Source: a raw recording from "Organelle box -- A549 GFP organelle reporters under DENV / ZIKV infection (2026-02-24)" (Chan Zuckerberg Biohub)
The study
Live A549 human lung adenocarcinoma cells, each well carrying one GFP-tagged organelle marker, were imaged in 3D every 6 hours on a spinning-disk confocal. There were two uninfected replicate wells, one Dengue-virus well and one Zika-virus well per marker.

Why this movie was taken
It is one field of an uninfected control well (B3), one of 17 control fields with this marker, collected for comparison with 9 Dengue and 9 Zika fields. It was not chosen for any event. Left: VPS35-GFP, a marker for retromer/endosomes, as the archive's maximum projection, which may not span the whole cell depth. Right: label-free phase of the same field, one plane, reconstructed from brightfield. There are four frames, at 0, 6, 12 and 18 h after the first; 0.352 µm per pixel, each panel about 210 µm wide. Fluorescence is reduced in size and shown at fixed contrast with gamma 0.7, so the brightest parts can saturate. Bleaching, drift and focus are uncorrected. Cells can move, divide or detach unseen between frames.

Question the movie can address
Without virus, how do the VPS35-GFP signal, cell shape and cell number compare across the four time points?

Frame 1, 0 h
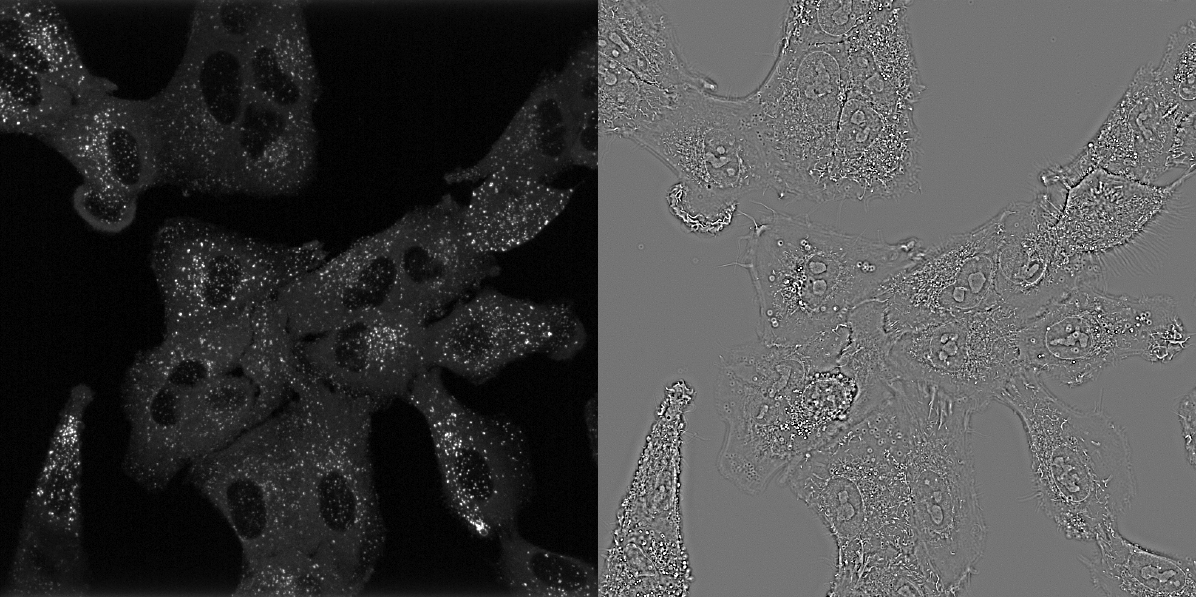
These A549 lung adenocarcinoma cells are sorting endocytosed membrane proteins, and VPS35-GFP marks the machinery. VPS35 is the scaffold of retromer (VPS26-VPS35-VPS29), which other work shows is recruited to endosomes by Rab7 and sorting nexin 3 (PMC6031384). There it rescues cargo such as the glucose transporter GLUT1 and returns it to the plasma membrane; its part in returning the mannose-6-phosphate receptor to the trans-Golgi is disputed (PMC7420817). Retromer cycles on and off membranes, so the puncta report endosome-bound complex and the haze mostly the cytosolic pool. With no virus here, the field gives the baseline for endosome pattern, cell shape and cell number.

At the start, the cells hold many separate endosomes spread through the cytoplasm, and several concentrate them beside the nucleus, probably where microtubules converge near the centrosome. Nuclei exclude the cytosolic pool; the dots over them are probably endosomes above or below, superimposed by projection. Punctum brightness differs between neighbours, perhaps through expression level or cell thickness.

The culture is subconfluent: about 25 nuclei are in view and cells cover roughly 60% of the substrate, mostly as flat, spread cells in connected islands, with clear interphase nucleoli. Fine fibres fringe one cell near the upper-right island, suggesting edge retraction, while two cells push wrinkled, probably ruffling lobes into open substrate. A compact, strongly granular cell within the central cluster keeps a faint nuclear void and its own VPS35 puncta, so it is probably a thick but intact cell rather than a dead body.

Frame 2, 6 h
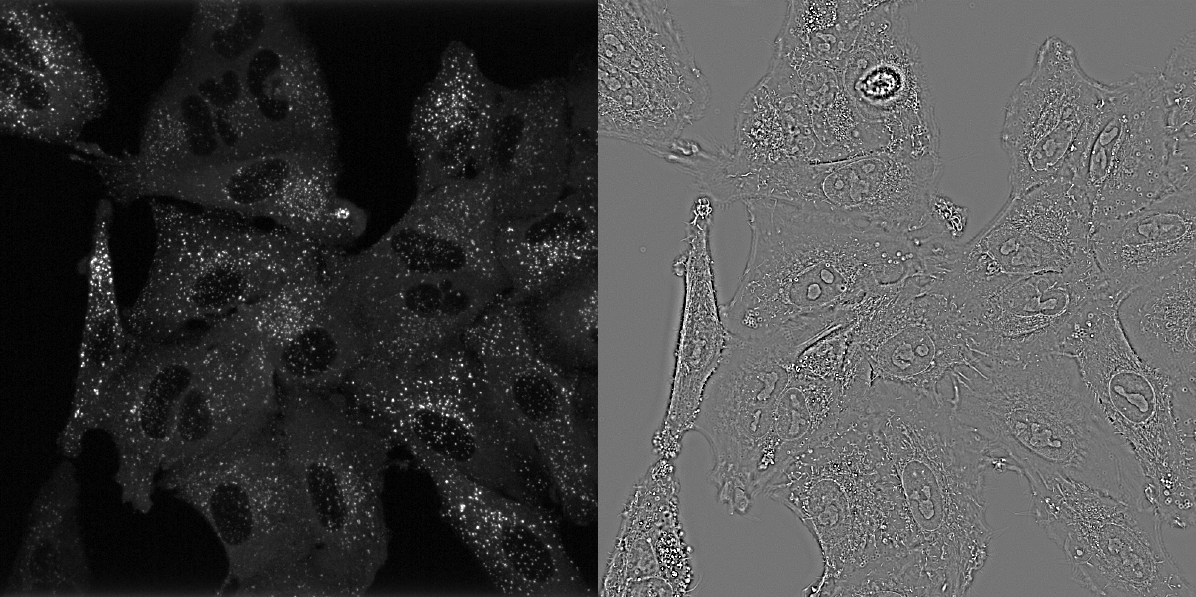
The cells have spread and migrated into open substrate, while their retromer system stays much as it was. Cover rises from roughly 60% to about 75% while the nuclei in view stay at about 25 to 27, so spreading and movement, rather than added cells, explain most of the gain. On the right, broad flat cells now meet across former gaps. A slender, punctum-rich cell lies along the left edge of the central group; it is probably the tapered cell from the lower-left margin, which would have stretched and moved its nucleus about 55 µm, or roughly 9 µm per hour. No clear mitotic figure is in view.

VPS35 still marks many discrete endosomes over a cytosolic haze, at an unchanged density per covered area and with juxtanuclear concentrations in several cells, so closer contact has not visibly shifted this baseline. At the base of a wrinkled, probably ruffling tip of one upper-island cell, puncta crowd into a ring about 4 µm across with a dim centre. Macropinosomes form at the base of ruffles (PMC2576169) and carry VPS35 on their recycling tubules (PMC8325962), so this could be endosomes around, or retromer on, a macropinosome.

The compact granular cell is no longer in its earlier form; a narrow granular cell nearby may be the same cell respread, but identity is uncertain. A new refractile round body about 15 µm wide overlies the upper island, where a small patch of VPS35 haze cuts into a nuclear void. It is more likely a dying or loosely attached cell, pressed onto or perhaps engulfed by the cell beneath, than mitosis.

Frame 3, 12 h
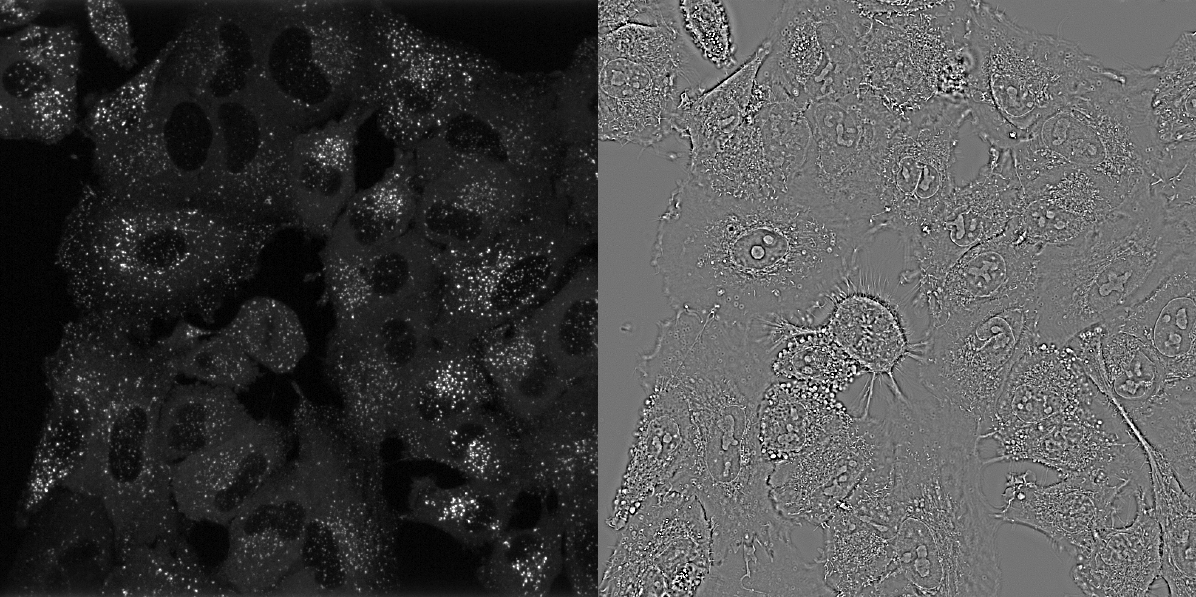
The culture is now visibly dividing. A cell at the edge of the central gap has rounded up, tethered by radiating retraction fibres. Its VPS35 haze fills the cell except for a narrow dark bar about 11 µm long and 4 µm wide, probably chromosomes on a metaphase plate seen edge-on after nuclear envelope breakdown. Its endosomes are separate puncta scattered through the cytoplasm, without a juxtanuclear cluster. In other human cells, RAB5 endosomes gather at the spindle poles at the onset of mitosis and then disperse, some entering the spindle (PMC6163544); the scattered pattern here fits the dispersed stage, although this is a different endosome marker.

More nuclei are in view, about 33, especially on the right, where smaller cells sit close together. Division probably contributes, but migration into the field cannot be excluded. Several of these cells gather endosomes into compact juxtanuclear clusters, while a broad, flat cell on the left keeps brighter puncta around its nucleus and others out to its periphery. Endosome layout therefore varies with cell state and shape without virus. The puncta ring seen at 6 h is no longer recognisable, so it was probably transient or its cell moved.

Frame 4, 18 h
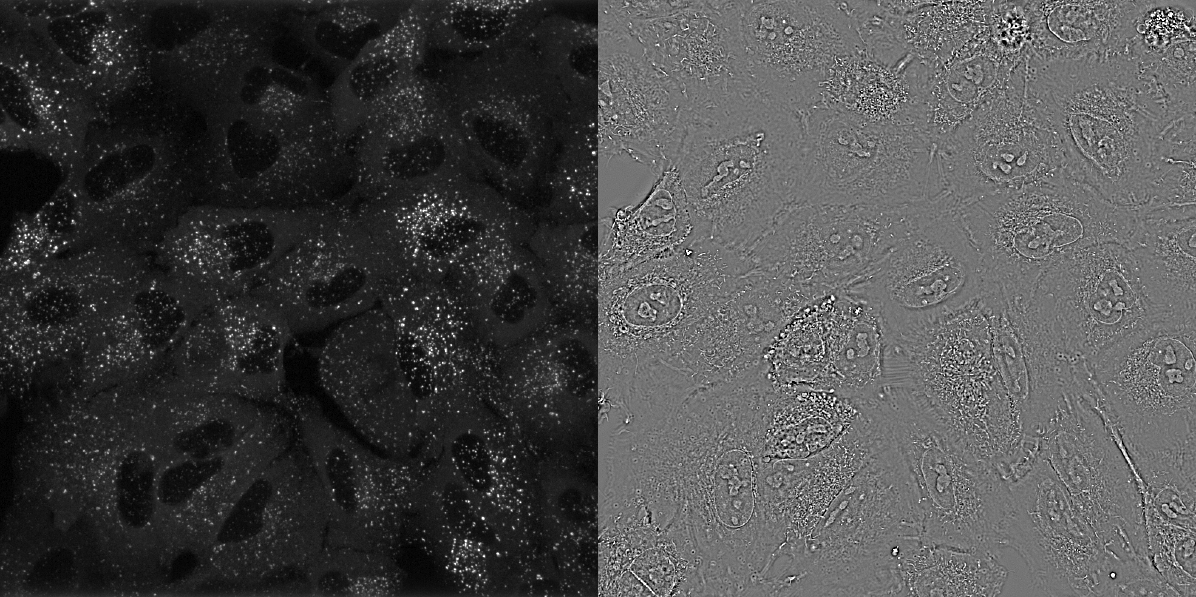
The culture has closed into a nearly continuous sheet, leaving only small openings. Cells now cover most of the open substrate on the left and much of the central gap. Nuclei in view rise only modestly, from about 33 to 36, but the covered area rises by a similar fraction, so the area per nucleus stays near 1,200 µm². Added cells, by division or by migration into the field, can therefore account for most of the closure without further flattening.

The mitotic cell is no longer rounded. A flattened cell with a clear interphase nucleus lies near its former site, beside the persistent granular cell, and could be a daughter. Mitosis probably finished unseen, since it usually takes about an hour, but I cannot match two daughters. Across the remaining gap, a large cell drawn back from its neighbours holds only fine, scattered puncta and shows no distinct nuclear void or nucleoli. It could be entering or leaving mitosis, or thick cytoplasm or an overlapping neighbour could hide its nucleus. Refractile bodies at the upper edge are probably dead or loosely attached cells.

Retromer still marks discrete endosomes over a cytosolic haze. Many cells gather puncta on one side of the nucleus, while broad cells keep sparser ones. Across 18 h, uninfected cells change shape and density far more than their VPS35 pattern: puncta stay near 60 per 1,000 µm² of covered area with no field-wide widening. Cell-to-cell variation is therefore the baseline for infected wells.

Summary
Retromer assembles on endosomes, sorts receptors and transporters away from lysosomes, and exchanges with a cytosolic pool. VPS35-GFP shows both states as puncta over haze, although it does not show cargo movement. At 0 h, spread A549 cells formed islands with scattered endosomes and, in some cells, juxtanuclear concentrations. By 6 h, cells occupied more substrate, mainly on the right, with hardly more nuclei and little change in retromer pattern. At 12 h, nuclei were clearly more numerous, several small cells held compact juxtanuclear clusters, and one cell had rounded up with retraction fibres and a dark central bar, probably in metaphase, its puncta scattered. By 18 h, the cells formed a nearly continuous sheet with small openings, and the rounded cell was gone, probably having divided and respread unseen. Spreading and movement probably dominated the first six hours; added cells, by division or immigration, account for most later closure. Throughout, cells kept discrete VPS35-positive endosomes, arranged differently from neighbour to neighbour.

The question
This movie answers the question partly. Nuclei in view went from about 25 to 26, 33 and 36, give or take a few at the edges and overlaps, while cover rose from roughly 60% to over 95%, taking cells from islands to a near-continuous sheet. Most stayed flat; the clear rounding at 12 h was local. VPS35 puncta persisted in all four frames at about 60 per 1,000 µm² of covered area, without field-wide loss, enlargement or collapse of endosomes; one field from each of the two control wells gave similar values. Division cannot be separated from migration across the field edges, and cells cannot be tracked reliably over six-hour gaps. Retromer abundance was not measured: projection depth, cell thickness, focus and bleaching affect brightness. One field cannot represent the control population.

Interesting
First, the probable metaphase cell at 12 h has scattered puncta, whereas several neighbours cluster theirs beside the nucleus. Retromer may stay endosome-bound while endosomes disperse in mitosis. I am fairly confident of mitosis, but less so of the dispersal because rounding changes the projection. A large 18 h cell with no distinct nuclear void has similarly fine, scattered puncta and could be a second case, at low confidence. Imaging every few minutes with DNA and tubulin labels would test it.

Second, strongly granular cells occur centrally in all frames, and at 12 and 18 h their coarse granules lack a matching set of bright VPS35 puncta. Lipid droplets are the likelier guess, since in one long-term study A549 cells held lipid droplets by day 11 but multilamellar bodies only by day 21 (PMC5085087); stress vacuoles remain possible and confidence is low. BODIPY, ABCA3 and viability stains would separate these.

Third, the 6 h puncta ring sits at the base of a wrinkled, refractile cell tip that resembles ruffling lobes on other cells at 0 h. Macropinosomes form at the base of ruffles (PMC2576169) and VPS35 lies on their recycling tubules (PMC8325962), so a macropinosome is plausible, although endosomes crowded into a retracting tip would look similar. Confidence is low. Fast 3D imaging with fluorescent dextran and a membrane dye would distinguish them.

